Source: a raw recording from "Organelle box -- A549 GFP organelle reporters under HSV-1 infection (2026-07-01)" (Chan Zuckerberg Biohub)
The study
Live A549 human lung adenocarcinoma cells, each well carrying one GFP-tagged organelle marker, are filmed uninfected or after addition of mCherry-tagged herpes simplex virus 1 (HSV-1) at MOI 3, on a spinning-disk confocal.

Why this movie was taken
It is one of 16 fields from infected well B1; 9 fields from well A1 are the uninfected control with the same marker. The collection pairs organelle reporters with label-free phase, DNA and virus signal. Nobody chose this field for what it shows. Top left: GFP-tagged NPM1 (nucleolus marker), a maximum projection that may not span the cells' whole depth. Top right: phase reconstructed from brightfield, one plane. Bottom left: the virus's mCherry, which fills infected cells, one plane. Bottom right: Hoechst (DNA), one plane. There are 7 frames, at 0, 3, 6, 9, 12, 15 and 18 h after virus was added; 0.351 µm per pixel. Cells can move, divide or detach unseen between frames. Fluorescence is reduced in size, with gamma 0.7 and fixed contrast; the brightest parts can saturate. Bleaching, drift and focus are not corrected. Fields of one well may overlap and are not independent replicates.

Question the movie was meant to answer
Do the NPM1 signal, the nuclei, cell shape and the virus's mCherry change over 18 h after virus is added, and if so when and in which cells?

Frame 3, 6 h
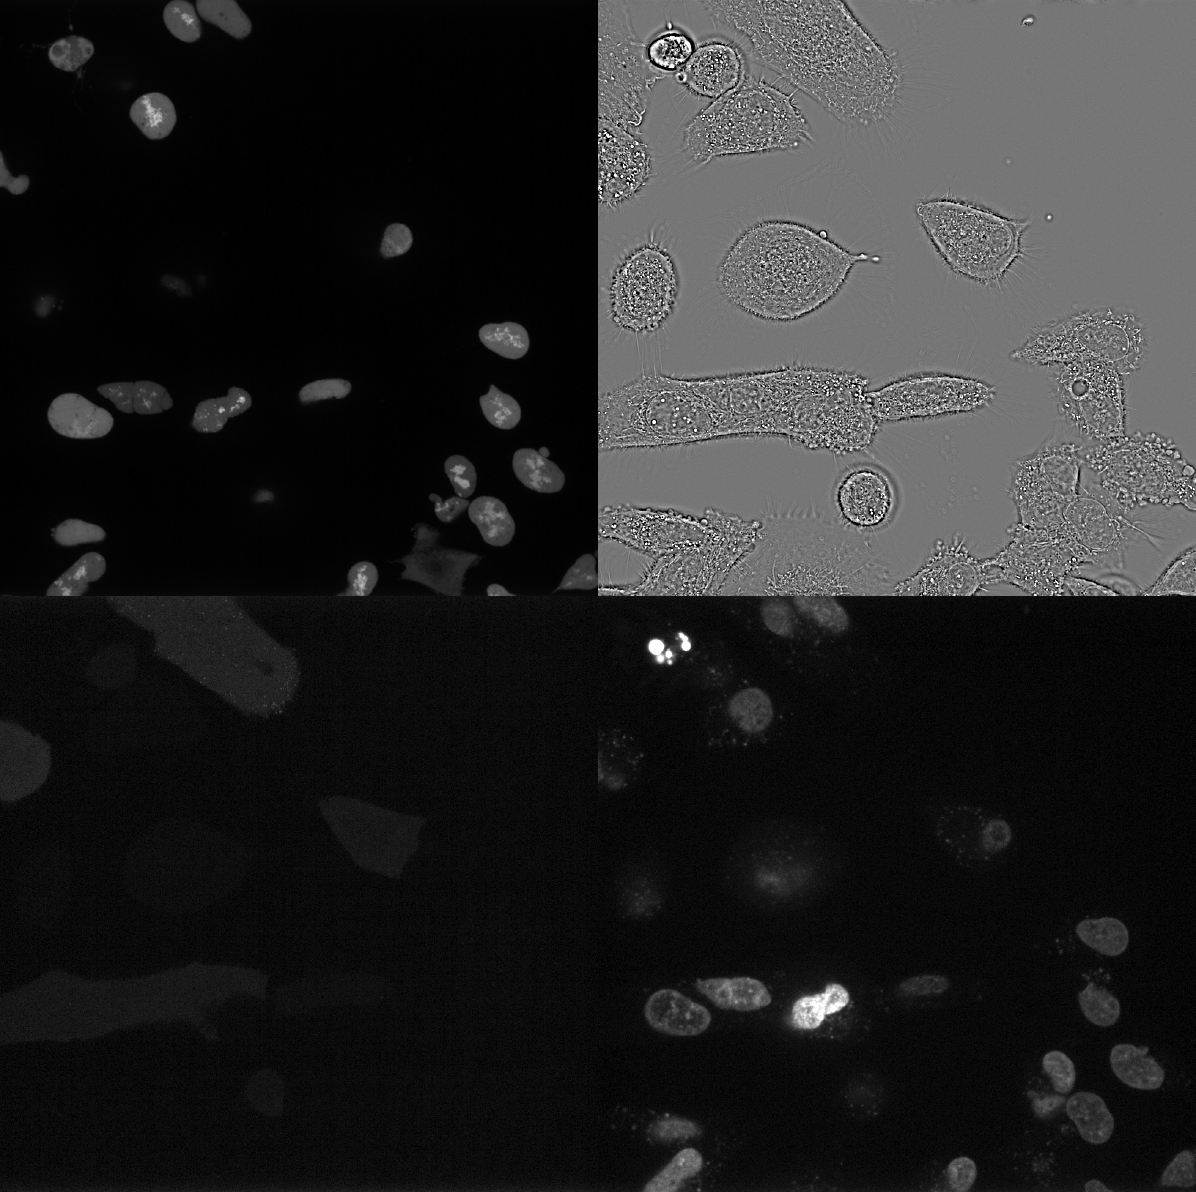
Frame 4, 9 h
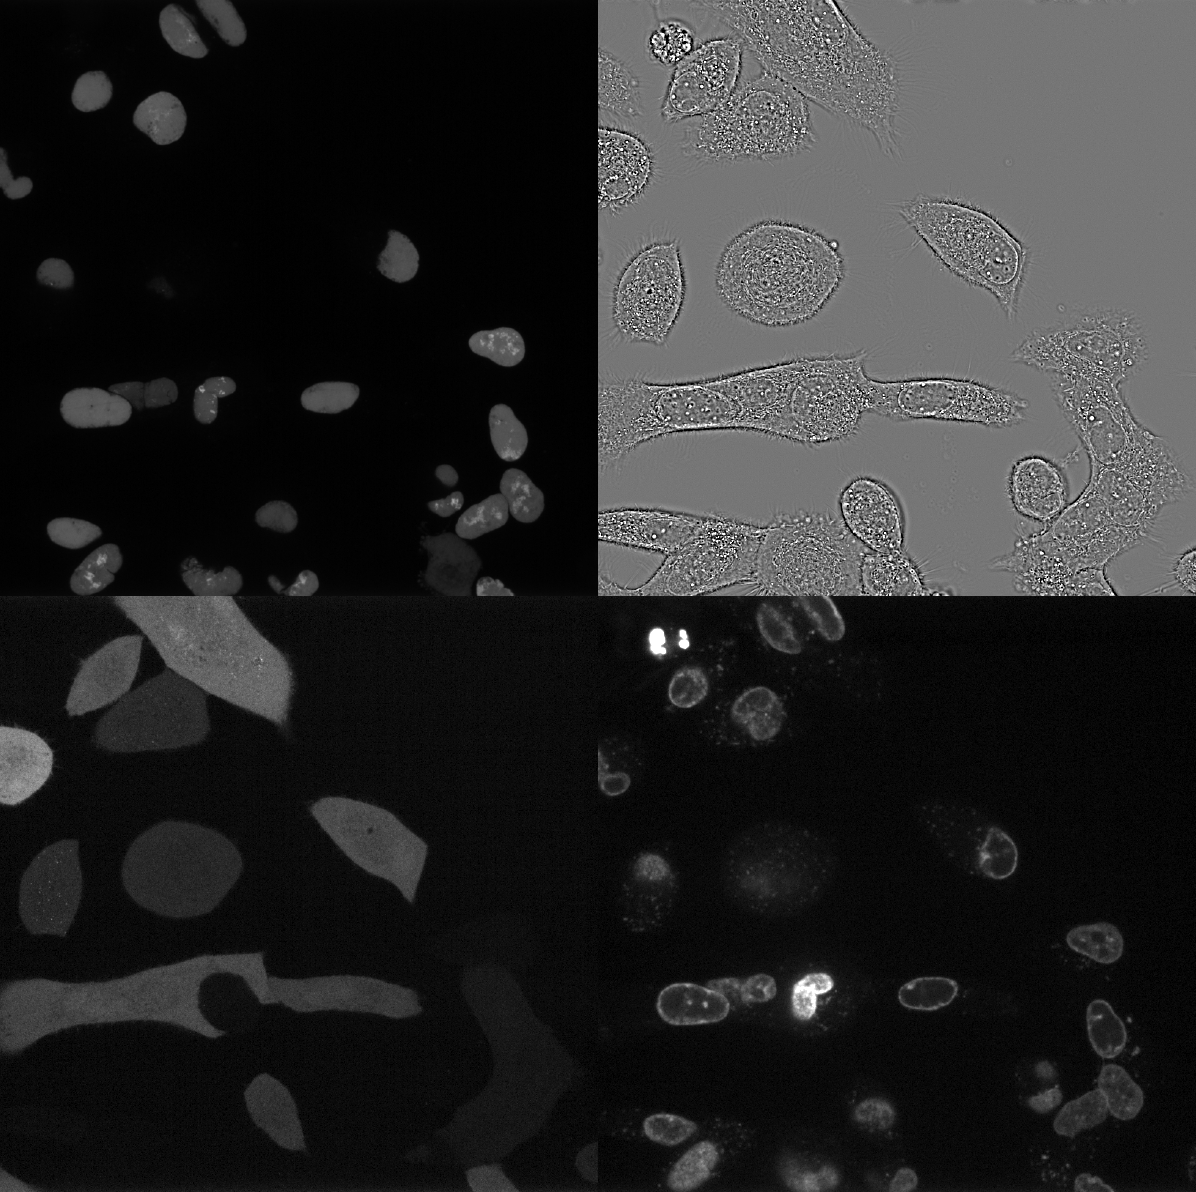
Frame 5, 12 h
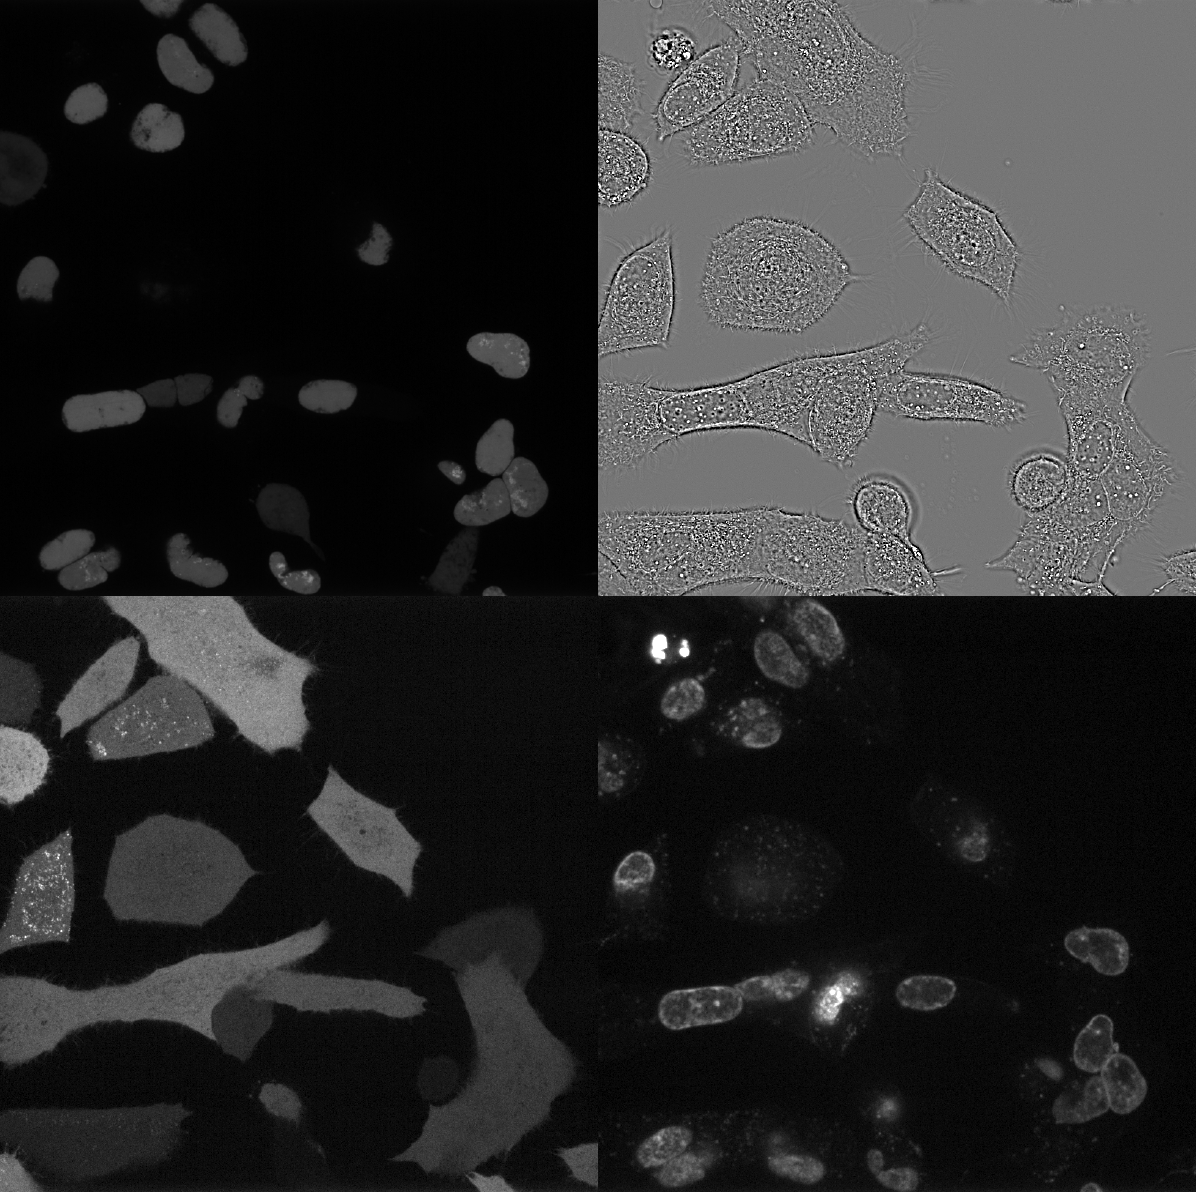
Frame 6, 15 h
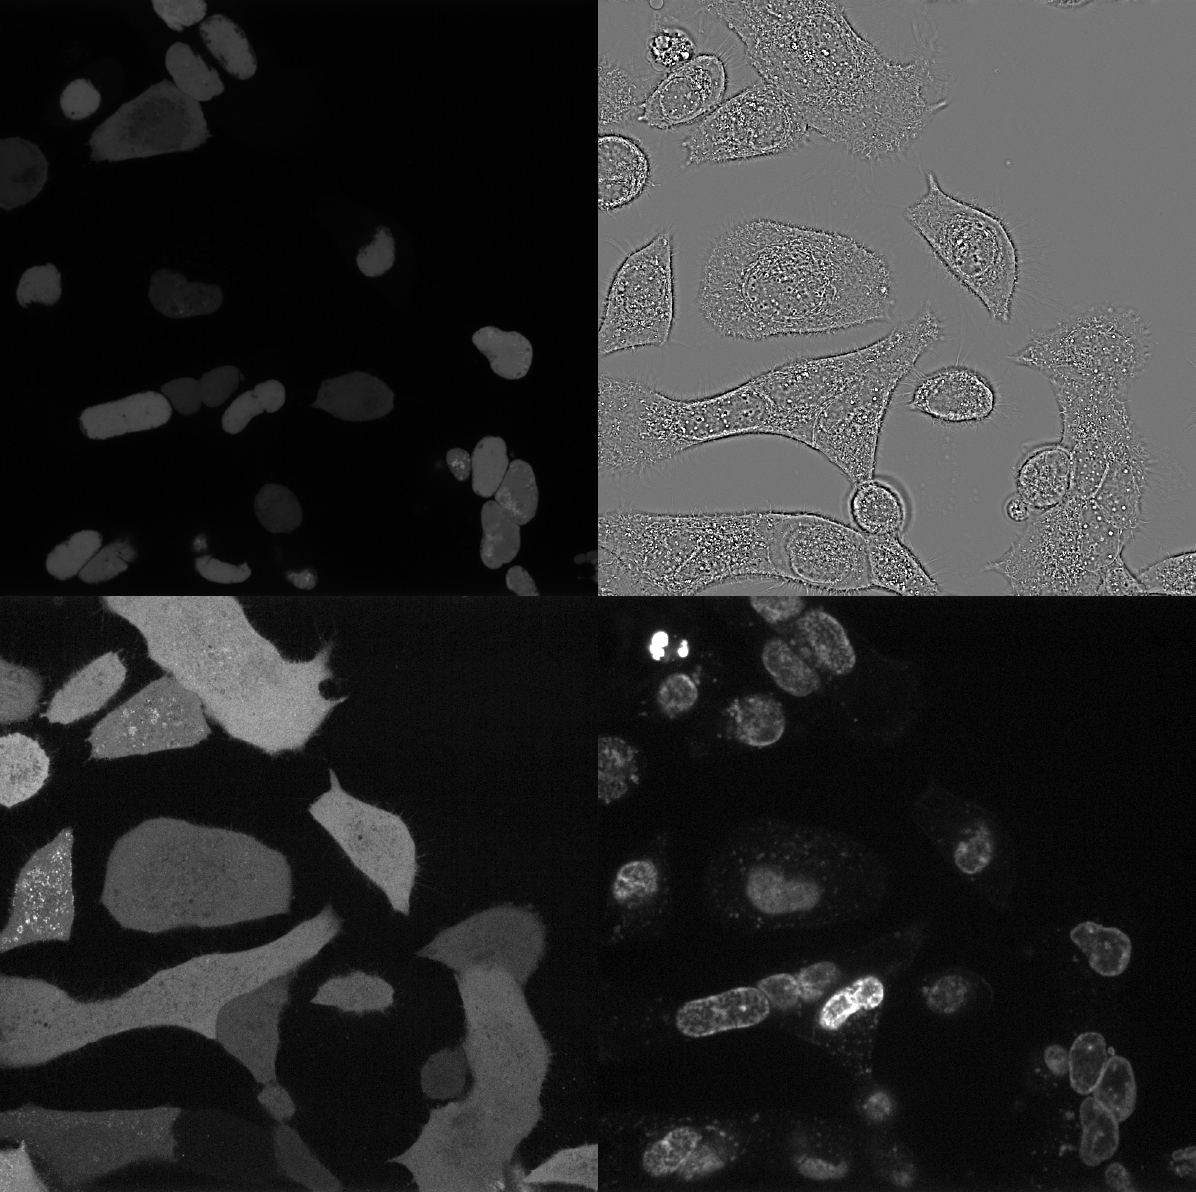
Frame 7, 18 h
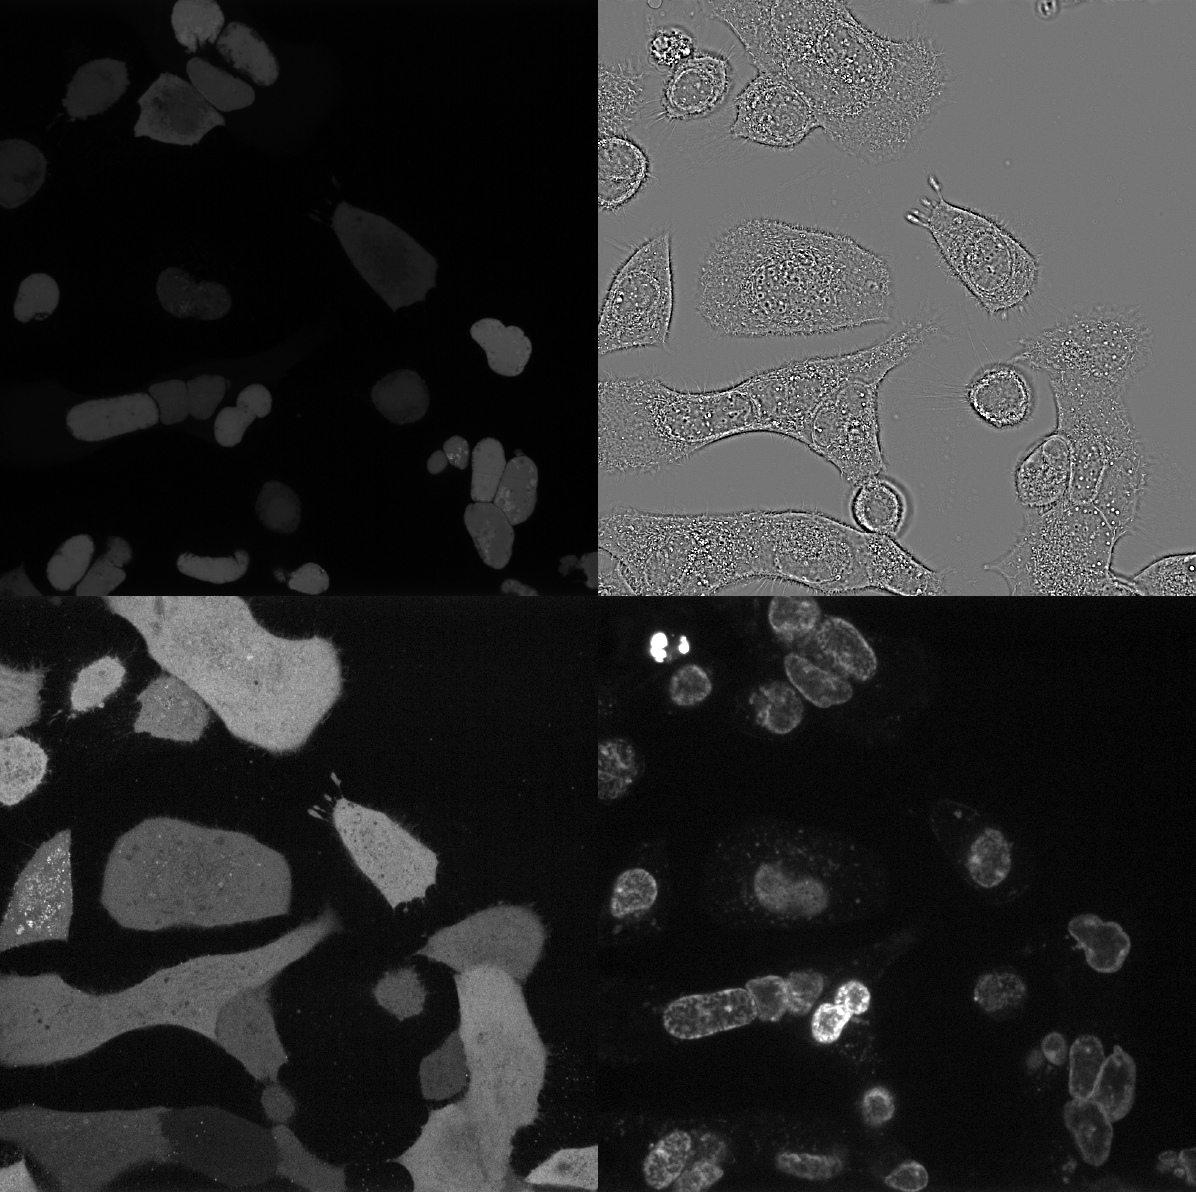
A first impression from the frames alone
NPM1 escapes from nucleus to whole cell in cell-by-cell, mostly single-interval switches while chromatin stays nuclear. Seen: in successive infected cells GFP-NPM1 is nuclear in one frame and fills the cell body in the next, while a Hoechst-stained nucleus and cytoplasmic mCherry remain. The upper-right cell does this between 15 and 18 h. The long body and large top cell instead show partial escape, with nuclei still brighter. Known: HSV-1 alters nuclear pores and envelope in other cells. Inference: nuclear containment may fail as a threshold event before plasma membrane rupture. Altered import or export, or loss of NPM1 retention after nucleoli dissolve, could look the same. Three-hour sampling cannot show how abrupt the step is, and diffuse mCherry is a poor permeability test if it is small enough to pass intact pores.

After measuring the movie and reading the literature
Nuclear protein floods infected cells, mostly stepwise
In six cells of one herpes-infected field, a nucleolar protein that had been confined to the nucleus filled the whole cell within one three-hour interval while a stained nucleus stayed visible; whether the nuclear barrier broke was not tested.

What cannot be tested comes first: this movie has no nuclear barrier, death or membrane-integrity reporter, and its 3 h sampling cannot time a step. The cause is therefore inference.

What is seen is solid. In 6 of 6 named infected cells, GFP-NPM1 is nuclear in one frame and fills the cell in the next, at the stated times. Cytoplasmic GFP is 0.3-2.6% of nuclear beforehand, and the nuclear/cytoplasmic ratio afterwards is 0.65-1.06. A Hoechst-stained nucleus remains in all six. GFP is unsaturated, and neighbours in the same frames stay nuclear. Maximum projection cannot create cytoplasmic filling, but it may miss depth, hide nuclear exclusion and spoil sums; coarse sampling may make a drift look abrupt.

The step is not always clean. A faint rise comes one frame earlier in 3 of 6, is absent in UL and B13b, and a cell that never switches creeps to 3.8%. Two cells in other fields, B3a and B13b, are caught part-way.

Elsewhere, whole-cell GFP with a nucleus appears in 3 of 3 infected fields of the same well. Of eight candidates, four are clearly tracked switches, in 2 of 3 fields. Uninfected cells also show whole-cell NPM1 during and just after division, sometimes for 3 h, and an automated area score did not separate the wells. The distinction rests on Hoechst shape: infected cells keep a rim or clumped nucleus. Only 2 of 9 control fields were opened and not every control cell was checked.

In 3 of 6 cells NPM1 lay evenly in the nucleus for 3-6 h and stayed confined, so losing nucleolar binding is not enough in those. Late failure of containment is the leading inference, about 50%, perhaps as part of dying. An NPM1-selective transport or binding change is about 30%, helped by ratios below 0.9 in UR, UL and B3a. mCherry is kept or rises in 5 of 6 and falls somewhat in small UL; this suggests no gross plasma membrane rupture but does not test the nuclear barrier. Summed GFP falls in slender, lower, B13a and B3b, which pure redistribution would not predict, though projections of rounded cells also lower it. Only slender clearly retracts.

The record has no paper. The nearest opened work shows HSV-1 impairing pores and envelope by microscopy; UL24-driven NPM1 redistribution is known. What may be new is the per-cell live timing, but key envelope-breakdown papers could not be opened. Fast imaging with an inert nuclear cargo, lamin and a membrane dye would decide.

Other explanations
1. Altered NPM1 import, export, modification or binding with an intact barrier: about 30%. For: NPM1 shuttles; N/C below 1 in several cells. Against: 4 of 6 settle at 0.95-1.06. Not testable here.
2. Loss of nucleolar retention alone: below 5% for the 3 cells with a nucleoplasmic phase of at least 3 h; not tested in the other 3.
3. Mitosis or mitosis-like breakdown: about 7%. For: same whole-cell GFP in uninfected mitosis, sometimes lasting 3 h. Against: Hoechst keeps a rim or clumped nucleus without a plate in 6 of 6; UR and small UL rest on one frame.
4. Apoptosis or general dying as trigger: about 20%, overlapping with barrier failure. For: slender retracts; lower rounds by eye. Against: no fragmented DNA in the six; UR keeps its area.
5. Fusion with a bright neighbour: possible in B3d; not for isolated UR, slender, lower.
6. Focus, projection, bleaching, display: below 5% for the switch. Maximum projection cannot add GFP across a whole cytoplasm, and neighbours in the same frames stay nuclear. But it may not span the cell (a dim central nucleus fades at 6-12 h and returns at 15 h), it can hide nuclear exclusion under overlying cytoplasm, and it makes sums unreliable. Hoechst and mCherry are one plane. Three-hour excerpting can make a slow drift look like a step.

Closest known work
Nearest opened: PMC6584977 (passages): impaired nuclear pores and nuclear envelope in HSV-1 infected cells, Us3-dependent. Same proposed damage; by electron and confocal microscopy, no protein leak followed in living cells in the passages read.
PMC3019417 (opened in full, abstract only): HSV-1 UL24 redistributes B23/NPM1. Same protein and virus; no timed nucleus-to-whole-cell switch.
PMC5676043 (opened, passages): 400 tagged host proteins live in HSV-1 infected cells, every 20 min for 12 h. Closest method; passages report SLTM and YTHDC1 going to nuclear foci, not escape.
PMC8706699 (opened): no match for the breakdown terms.
Maric 2014 PMC4101023, Klupp 2011 PMC3147978, Grimm 2012 PMC3393528: herpesvirus-induced envelope breakdown, known by title only; not available.
PMC7948757 and PMC3814971: seen in search, not opened.
Left as possibly new: the live, per-cell, mostly single-interval whole-cell spread of NPM1, after a confined nucleoplasmic phase in 3 of 6. The unopened papers may already cover it.

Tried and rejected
Automated GFP-outside-Hoechst area did not separate wells: controls reach 0.25 (A6 frame 5) against 0.15-0.19 in late infected frames, and infected B13 is 0.28 at 0 h. It counts against any claim from whole-cell GFP alone. First ring measurement was quantised and ran outside rounded cells; replaced by checks. Whole-cell sums rejected as mass balance. My earlier wording that small UL and lower shrink is withdrawn: areas do not support it. My earlier 3-9 h confined phase is corrected to 3-6 h in 3 cells. The lower-right cell that is whole-cell from 0 h (B0) is not a switch: condensed bright DNA first, scattered Hoechst later, and no virus signal early. A last literature search was refused for quota, and no measurement calls remained for the second check.

